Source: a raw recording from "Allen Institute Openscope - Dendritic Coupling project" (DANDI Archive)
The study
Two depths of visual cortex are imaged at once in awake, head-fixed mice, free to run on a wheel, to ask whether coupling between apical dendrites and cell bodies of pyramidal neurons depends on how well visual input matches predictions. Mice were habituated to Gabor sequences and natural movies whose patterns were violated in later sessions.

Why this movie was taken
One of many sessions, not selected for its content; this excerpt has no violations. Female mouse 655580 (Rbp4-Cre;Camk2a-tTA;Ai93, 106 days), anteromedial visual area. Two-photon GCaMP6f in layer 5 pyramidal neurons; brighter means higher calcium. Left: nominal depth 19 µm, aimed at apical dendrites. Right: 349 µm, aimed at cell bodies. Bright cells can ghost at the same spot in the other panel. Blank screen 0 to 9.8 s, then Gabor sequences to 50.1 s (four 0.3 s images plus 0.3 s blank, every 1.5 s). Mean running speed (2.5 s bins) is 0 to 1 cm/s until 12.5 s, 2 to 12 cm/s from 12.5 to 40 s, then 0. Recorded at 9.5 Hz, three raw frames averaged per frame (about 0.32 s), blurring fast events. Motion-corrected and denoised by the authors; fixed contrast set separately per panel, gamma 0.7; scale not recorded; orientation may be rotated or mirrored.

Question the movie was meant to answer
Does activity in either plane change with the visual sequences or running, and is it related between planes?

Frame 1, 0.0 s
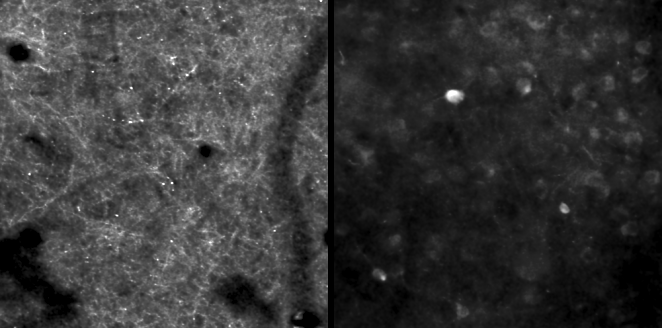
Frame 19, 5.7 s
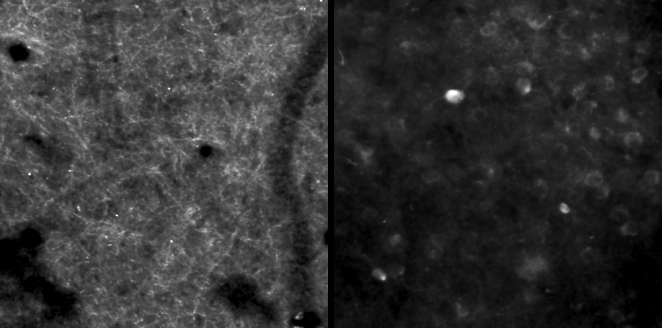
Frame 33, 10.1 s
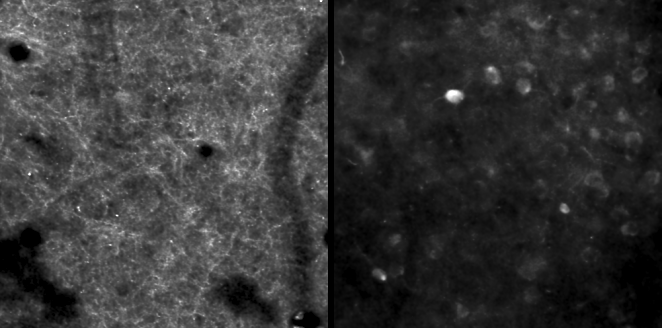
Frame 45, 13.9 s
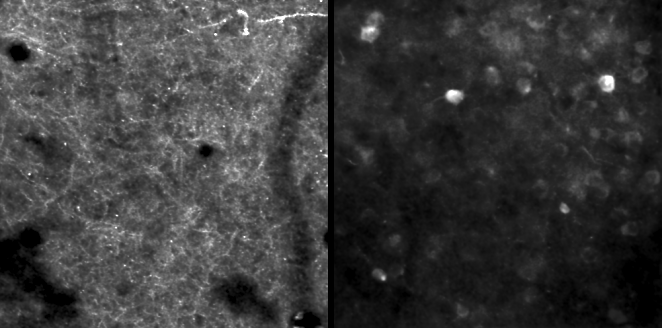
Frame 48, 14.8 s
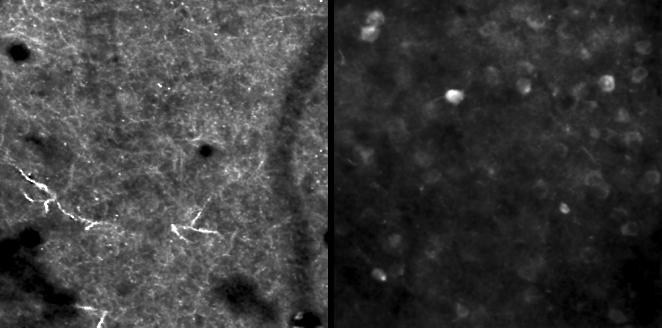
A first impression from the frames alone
Widely separated puncta share three multi-second 'on' periods, unlike the roughly one-second tuft flashes. Seen: the puncta pair below the small vessel and the distant single punctum are bright at 0.0 s and partly at 1.3 s, inconspicuous in most sampled frames from 2.8 to 15.8 s, bright again from about 19.9 to 25.5 s, weak or absent from 26.8 to 35.6 s, then bright with an extra member from 37.2 to about 41.3 s. Beads on the horizontal process follow roughly the same periods. Neighbouring dendritic events last only a few frames. Inference: these may be varicosities of one axon, perhaps a layer 5 collateral reaching layer 1, carrying sustained firing. If so, the superficial plane mixes axonal output with dendritic signal, which would bias any soma-tuft coupling measure. Spines, thin dendrites or slow focal drift are alternatives, although drift should change neighbouring fixed structures too.

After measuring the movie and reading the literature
Scattered dots flicker together, probably one axon
In one mouse, four tiny dots scattered over about a hundred image pixels at the brain surface brighten and fade together, often for seconds at a time, and at least three of them do so again two and four days later, as expected if they sit on one nerve fibre (probably an axon, not yet traced).

What could not be tested comes first: there is no z-stack, no traced fibre and no axon marker, so "axon" is an inference, and the local layer 5 origin suggested by the first reader found no support.

What is seen: four compact dots in the shallow plane, two just below and left of the small round vessel and two up to about 100 pixels away, rise and fall together. On day 106 all six pairs correlate at 0.94-0.97, against a 99.9th percentile of 0.90 for distant pairs and at most 0.75 for phase surrogates. Bouts last 1.3-4.1 s above half maximum, while 16 of 17 runs on five sampled dendrite segments last 0.3-0.9 s. Slowness alone is not special, since about half of all sites vary slowly. Only one bead of the horizontal process belongs to the group; seven do not.

Day 106 alone is open to a drift objection: the group correlates -0.60 with a 0.1-pixel shift and 0.47 with the panel mean. The same field two and four days later removes most of it. Dots were located by image registration, then refined within 2 pixels to the most variable pixel, not by correlation. Three of four dots co-vary on day 108 (0.94-0.96) and four of four on day 110 (0.81-0.88), with new time courses and no relation to the panel mean (0.12, -0.08). None of 708 displaced triads of the same shape matches on either day. Most other correlated pairs did not persist, and weaker members recur inconsistently.

Stable co-membership argues for one cell. An axon (about 75%) is favoured over thin or obliquely cut branches of one tuft (15-18%) because the spots are isolated, the stretch between two of them does not follow, and bouts are longer than in most sampled dendrites. Persistence does not separate these two. A few unshared events, in S and H on day 110, count against perfect identity. No deep cell follows the group (0.52, inside its null), although the same search succeeds for three of four tuft clusters; the source may lie outside the field. About seven bouts are too few to relate to running or stimulus.

Denoising and averaging may lengthen bouts but treat all sites alike, so they do not explain which dots group. Whether the authors' regions include these dots is untested.

The nearest paper I opened, PMC13537764, already excludes layer 1 axons from layer 5 tuft data; boutons of one axon are known to share most transients (PMC12488484). What is left is one example, in one mouse over three days, of a persistent, probably axonal group in a plane aimed at dendrites.

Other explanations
1. Thin or obliquely cut branches of one tuft, about 15-18%. For: tufts are highly correlated (PMC6974354), and this also explains the three-day persistence. Against: bouts are longer than in 16 of 17 runs on sampled dendrites, no co-active shaft, no deep match. Persistence does not separate it from an axon; a z-stack would.
2. Several axons driven together, about 5%. Persistence over three days makes it less likely; unshared events leave it open.
3. Spines on one dendrite, under 3%: the S-H midline does not follow.
4. Axial drift or motion, under 2%. Day 106 alone has weak shared slow signal (dy -0.60); days 108 and 110 do not (0.12, -0.08 with panel mean).
5. Crosstalk, under 2%: same-spot deep r 0.09, 0.55, 0.35, -0.35; B's 0.55 counts slightly for it, but no bright deep cell has the envelope.
6. Running or stimulus: r with speed 0.27 (0.37 at best lag). On day 106 the group is on at rest at 0-2 s and off during running at about 28-36 s; days 108 and 110 bouts fall at rest. About 7 bouts in all: too few for a claim either way.

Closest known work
PMC13537764 (opened, passages), nearest: two-photon imaging of layer 5 tufts in layer 1, frontal cortex; regions corresponding to axons in L1 were excluded. Same: layer 5 axons recognised as a contaminant of tuft imaging. Differs: viral ET labelling; no co-active dot group or bouts described in the passages read.
PMC12488484 (opened, passages): boutons on one corticostriatal axon share about 65-80% of transients, with bouton-specific events. Differs: striatum, traced axons.
PMC6974354 (opened, passages): tuft-wide correlated transients, and a warning that other cells' axons or dendrites can mimic local signals. Differs: V1, sparse label.
PMC11469677 (opened, passages): Rbp4-Cre labels IT and PT layer 5 cells; layer 1 label may be axonal or dendritic. Anatomy only.
PMC11281783 (opened, passages): cholinergic axons in visual cortex follow locomotion; different cell class.
Left as new: one three-day example of such a dot group in AM of this line and dataset.

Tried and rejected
Drift tests (weak shared signal on day 106, none on days 108 and 110). Deep soma search with shift null and three-day minimum (nothing). Crosstalk at the same spots. Running, lagged running and Gabor phase (no claim). Beads other than H (rejected). Weaker members: (223,236) and (210,242) recur on day 108 (0.93, 0.88) not day 110 (0.18, 0.05); (161,39), (173,63), (315,137) recur on neither. First mapping of A on day 108 went to a wrong site (r about 0), corrected by a tighter search. Other strongly correlated day-106 pairs mostly did not persist: 1 of 11 (day 108) and 2 of 18 (day 110) stayed above 0.8, which shows the group is unusual or that cross-day matching is often poor (only 85 and 112 of 198 sites matched).
Processing: authors' denoising, three-frame averaging and clipping smooth traces and can lengthen bouts, so exact durations are uncertain, and onset order between dots is untestable. Smoothing applies to all sites, yet none of 708 displaced triads on either day matched the group. The excerpt cuts the first bout and gives about 7 bouts in total. A projection is not involved.

